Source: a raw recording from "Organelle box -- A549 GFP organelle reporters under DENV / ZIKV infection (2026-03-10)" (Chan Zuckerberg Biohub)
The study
Live A549 human lung adenocarcinoma cells, each well carrying one GFP-tagged organelle marker, were imaged in 3D every 6 h on a spinning-disk confocal in two uninfected wells, a Dengue-virus well and a Zika-virus well.

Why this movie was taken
It is one uninfected control field (well A3) of the ACTB set, which has 31 control fields (wells A3, B3), 16 Dengue (C3) and 15 Zika (D3), collected for comparison between conditions. Nobody chose it for what it shows. Left: GFP-tagged ACTB, a marker for the actin cytoskeleton, as a maximum projection that may not span the cells' whole depth; gamma 0.7, fixed contrast, brightest parts can saturate. Right: label-free phase reconstructed from brightfield, one plane. There is no nuclear or infection channel. 0.353 µm per pixel. Only 4 frames, at 0, 6, 12 and 18 h after the first; filming began a few hours after virus was added to the infected wells. Cells can move, divide or detach unseen between frames. No correction for bleaching, drift or focus; fields of one well may overlap.

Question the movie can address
In uninfected cells, what do GFP-ACTB signal, cell shape, cell number and position do over 18 h, as a baseline for the infected wells?

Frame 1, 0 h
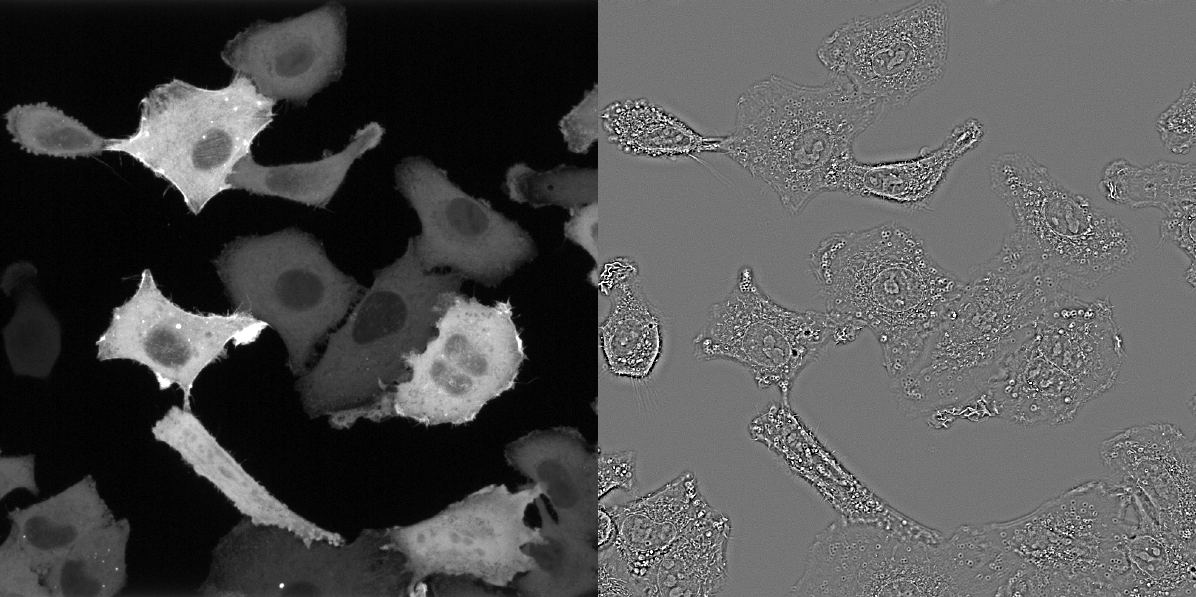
These are A549 cells, a lung adenocarcinoma line, growing as a sparse epithelial-like sheet with open substrate around them. Their beta-actin cycles between soluble monomers and filaments: branched networks push out lamellipodia and ruffles, bundles form filopodia, and contractile bundles with myosin pull on adhesions. GFP-ACTB labels both pools, so the diffuse cytoplasmic signal is probably largely monomer plus fine, unresolved mesh, while sharp edges and lines report concentrated filaments. This uninfected field asks how much actin, shape, number and position vary over 18 h without virus.

The cells are now attached, spread and polarised to different degrees. Several are angular, with concave, actin-rich edges between pointed corners, as expected of tension between adhesions; others are elongated, one tapering into a long process with a ruffled tip. Fine spikes and very bright patches at some margins suggest filopodia and ruffles. Nuclei exclude much of the marker, and the parallel lines across one are probably fibres above or below it, merged by projection. One bright cell contains several nuclear profiles, suggesting multinucleation or a lobed nucleus. Marker level differs greatly between neighbours, most likely reflecting expression rather than total actin. No labelled cell is clearly in mitotic rounding; one rounded, refractile cell cut by the field edge carries almost no marker, so phase shows it but GFP does not, and whether it is mitotic or dying is unclear. A single frame cannot show which cells are migrating.

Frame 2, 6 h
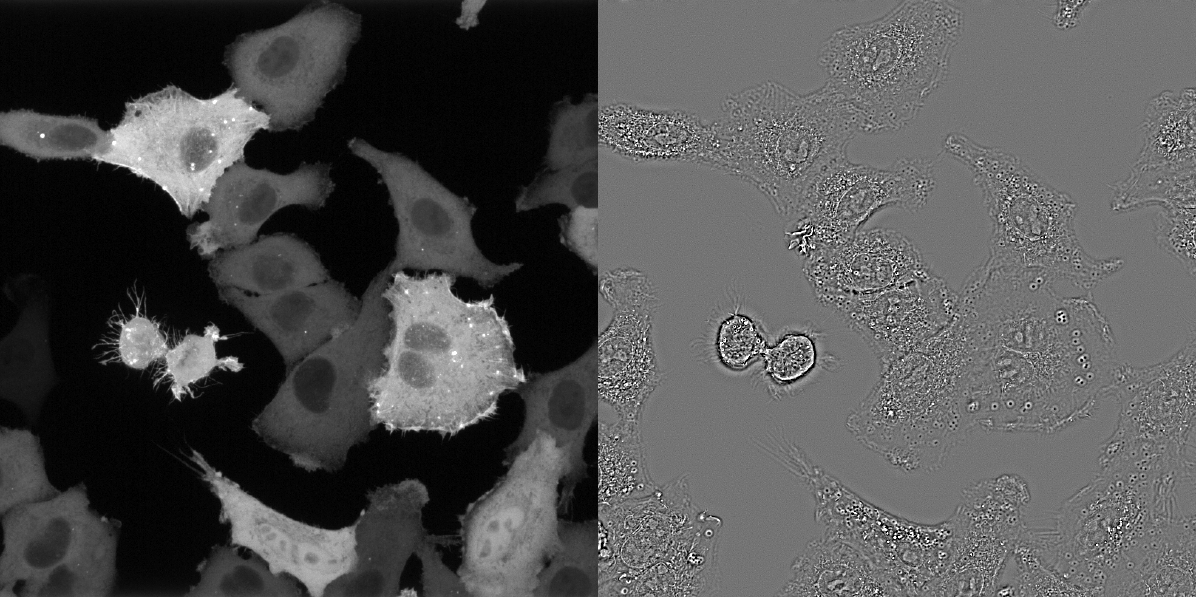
Uninfected cells are dividing and crawling, so the baseline already includes large shape changes. The bright angular cell has probably gone through mitosis: in its place two rounded daughters sit side by side, joined by a narrow bridge, as in late cytokinesis. Fine GFP-ACTB spikes radiate from them, probably retraction fibres, which in other cultured cells tether the rounded cell and guide respreading (PMC7614879); ruffled tufts suggest respreading has begun. The dim cell nearby has probably divided too, earlier in the interval, since two flat cells with similar marker level and smaller nuclei (about 130 to 140 µm² each, against about 185 µm² before) now share its place, split by a thin gapped border; a neighbour moving in is less likely.

The spindle-shaped bright cell has apparently shifted and broadened, leaving thin trailing strands, consistent with myosin-driven rear retraction on adhesions that release late. The upper bright cell stays put but reorganises its contractile actin: short bundles are clearer at its margin, while the parallel lines that crossed its nucleus are no longer resolved, so such fibres can be lost without division. The bright multinucleate-looking cell has spread further, by roughly half in area, and now clearly shows two nuclei, favouring binucleation over a lobed nucleus.

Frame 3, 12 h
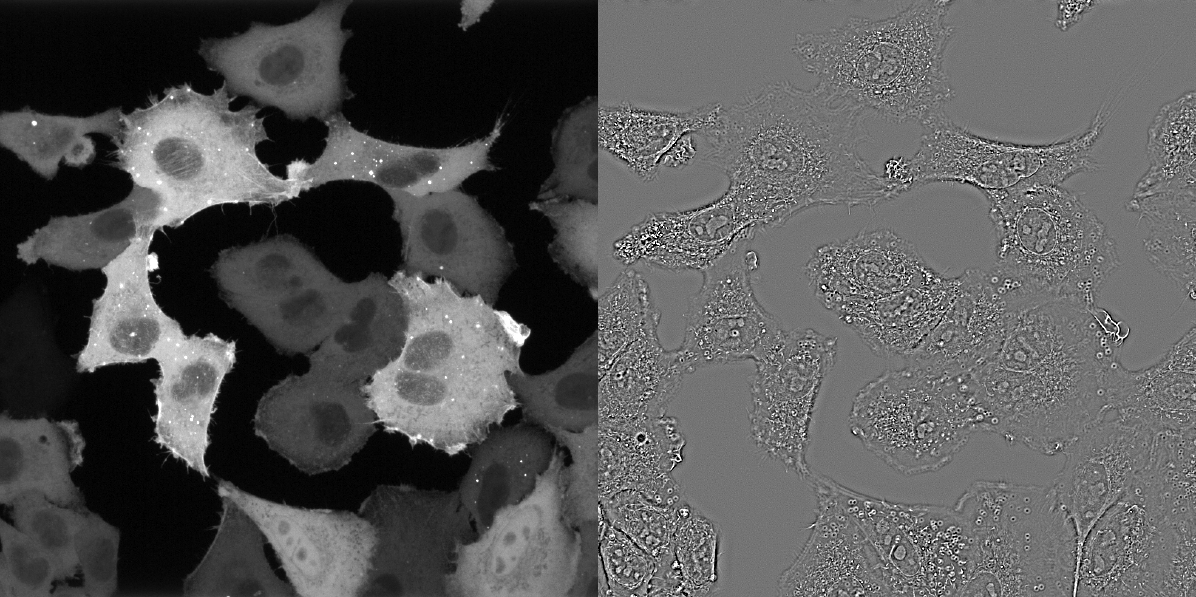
The sheet has gained another probable division that earlier frames did not show: the large dim cell beside the bright binucleate one, which kept a single oval nucleus of 230 to 270 µm² through 6 h, has been replaced by two cells of the same marker level, with nuclei of about 155 to 160 µm² each, drawn apart at a narrow waist. One nucleus is strongly lobed; mitosis itself fell between frames. The bright daughters have completed the change from mitotic rounding to attached interphase form: both are flat and angular, each with one nuclear region, concave actin-rich margins and short spikes. They have probably rebuilt adhesions and turned cortical actin back into spreading protrusions and contractile edges. They still touch, so the frame cannot show whether abscission is complete.

The earlier dim pair now shows no clear border between its nuclei in either channel, although a cleft against the neighbour is still visible. Either their contact has closed too tightly to resolve, or cytokinesis has regressed, leaving one binucleate cell. A small separate dark body beside one nucleus could be a micronucleus or a nuclear lobe.

The upper bright cell has extended toward a neighbour, with fibres converging at the contact, and parallel bundles cross its nucleus again after being unresolved at 6 h, consistent with renewed contractile tension. Several other dim cells have moved too far to match. The large binucleate cell keeps both nuclei.

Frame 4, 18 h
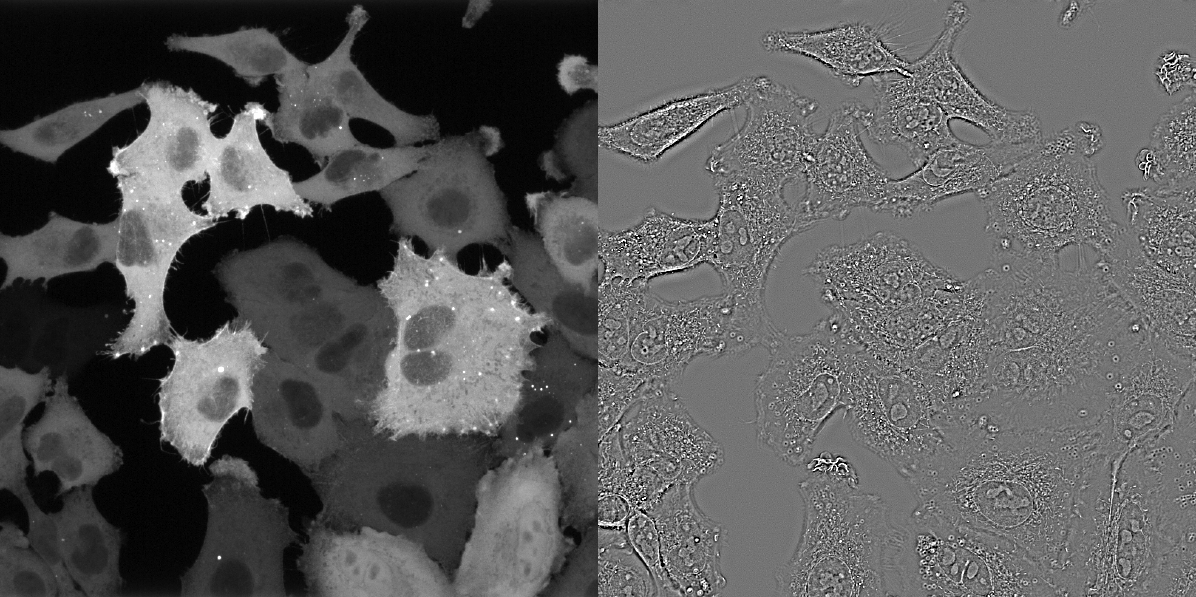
The uninfected sheet is still proliferating and spreading: labelled cells now cover about two thirds of the field, against 57% at 12 h. The large upper bright cell, which had one fibre-crossed nucleus of about 190 µm², has probably divided: two similarly bright cells with nuclei of roughly 115 and 135 µm² now occupy its place, joined along part of their border, with ruffled, spiky margins. No parallel bundles cross these nuclei. Mitotic rounding could have dismantled them, but the same lines were also unresolved at 6 h without a division, so their absence alone does not prove mitosis. The cells above the pair also outnumber those there at 12 h, so another division is likely, but parentage is uncertain.

The earlier daughters have apparently pulled apart. One has elongated toward the upper pair, its nucleus drawn into a wedge with faint lengthwise streaks, probably by axial tension; only its spiky tail still lies near its sister, which makes completed abscission likely. Its border with the upper pair is not resolved.

The first dim pair's nuclei still show no clear border, so binucleation stays possible; the two cells from the other dim division remain as separate nuclei, now pressed against that pair as spreading closes gaps. The bright binucleate cell stays undivided and has spread further. Average marker brightness over the covered area is essentially unchanged, so control variation is mainly in shape, position, number and cover.

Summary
Uninfected A549 cells use one shared actin pool for adhesion, crawling and division, moving subunits between protrusive networks, contractile bundles and the mitotic cortex. At 0 h they were spread and polarised, with ruffles, spikes and concave edges suggesting tension between adhesions. By 6 h one bright cell had become two rounded daughters joined by a narrow bridge, bearing probable retraction fibres, and a dim cell had apparently divided or become binucleate. By 12 h the bright daughters had flattened, a second, larger dim cell had probably divided, and the upper bright cell had stretched toward a neighbour, with parallel bundles again crossing its nucleus. By 18 h that cell had probably divided too. One of the earlier daughters had elongated away from its sister, while a bright binucleate cell roughly doubled its spread area without dividing. Rebuilding adhesions after division probably restores traction, letting daughters disperse and fill open substrate. Mitotic entry, monomer-filament exchange and most migration paths were not seen.

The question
The movie answers partly. Cell number rises: one division is clear at 6 h, and others are inferred at 6, 12 and 18 h. By eye, cells increase from about 22 to about 34, give or take a few, counting those cut by the field edges; some of the gain may be cells entering. Labelled cells cover 45, 47, 57 and 66% of the field, and three other control fields, one from this well and two from the other, also grow their cover, by about 40 to 50%. Shape and position change strongly in every interval, with rounding and respreading (6 to 12 h), elongation and neighbour exchange (12 to 18 h). GFP-ACTB moves between edges, spikes and bundles, but its average over the covered area stays within a few per cent here and within about 10% in those controls. Saturation touches under 0.2% of the field and is a minor limit; projection and uncorrected bleaching or focus could still hide a small trend. This one field cannot set normal rates or show viral effects, which need all control and infected fields.

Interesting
1. Nuclear marker differs between cells. In two bright lower cells the nucleoplasm nearly matches the cytoplasm in every frame, leaving mainly small nucleolus-like bodies dark, whereas most nuclei are clearly darker than their cytoplasm. This could mean more nuclear actin (in other tumour cells, losing RASSF1A impairs actin export and raises it, PMC6694222), GFP cleaved from actin, or overlying cytoplasm in the projection. The pattern is fairly sure, its cause unknown; single z-planes, a nuclear stain and a GFP blot would test it.

2. The bright binucleate cell keeps two nuclei for 18 h without dividing, and the dim pair may be a second case. A thin line lies between the bright cell's nuclei in phase throughout, but no border continues through its cytoplasm, so binucleation is likely, two tightly joined cells less so. Arrest after failed cytokinesis is only a guess: fibroblasts can keep cycling after it (PMC554097), and 18 h may be within a normal cycle. Minutes-scale imaging with membrane and FUCCI markers would test both.

3. Parallel fibres cross the upper cell's nucleus at 0 and 12 h but are unresolved at 6 h, and absent from its probable daughters at 18 h. They may be a perinuclear actin cap, which other cells reorganise during interphase movement, dismantle at mitosis and rebuild over several hours (PMC3344930). The coming and going is fairly sure, the cap identity moderately so; z-stacks every few minutes and myosin inhibition would test this.

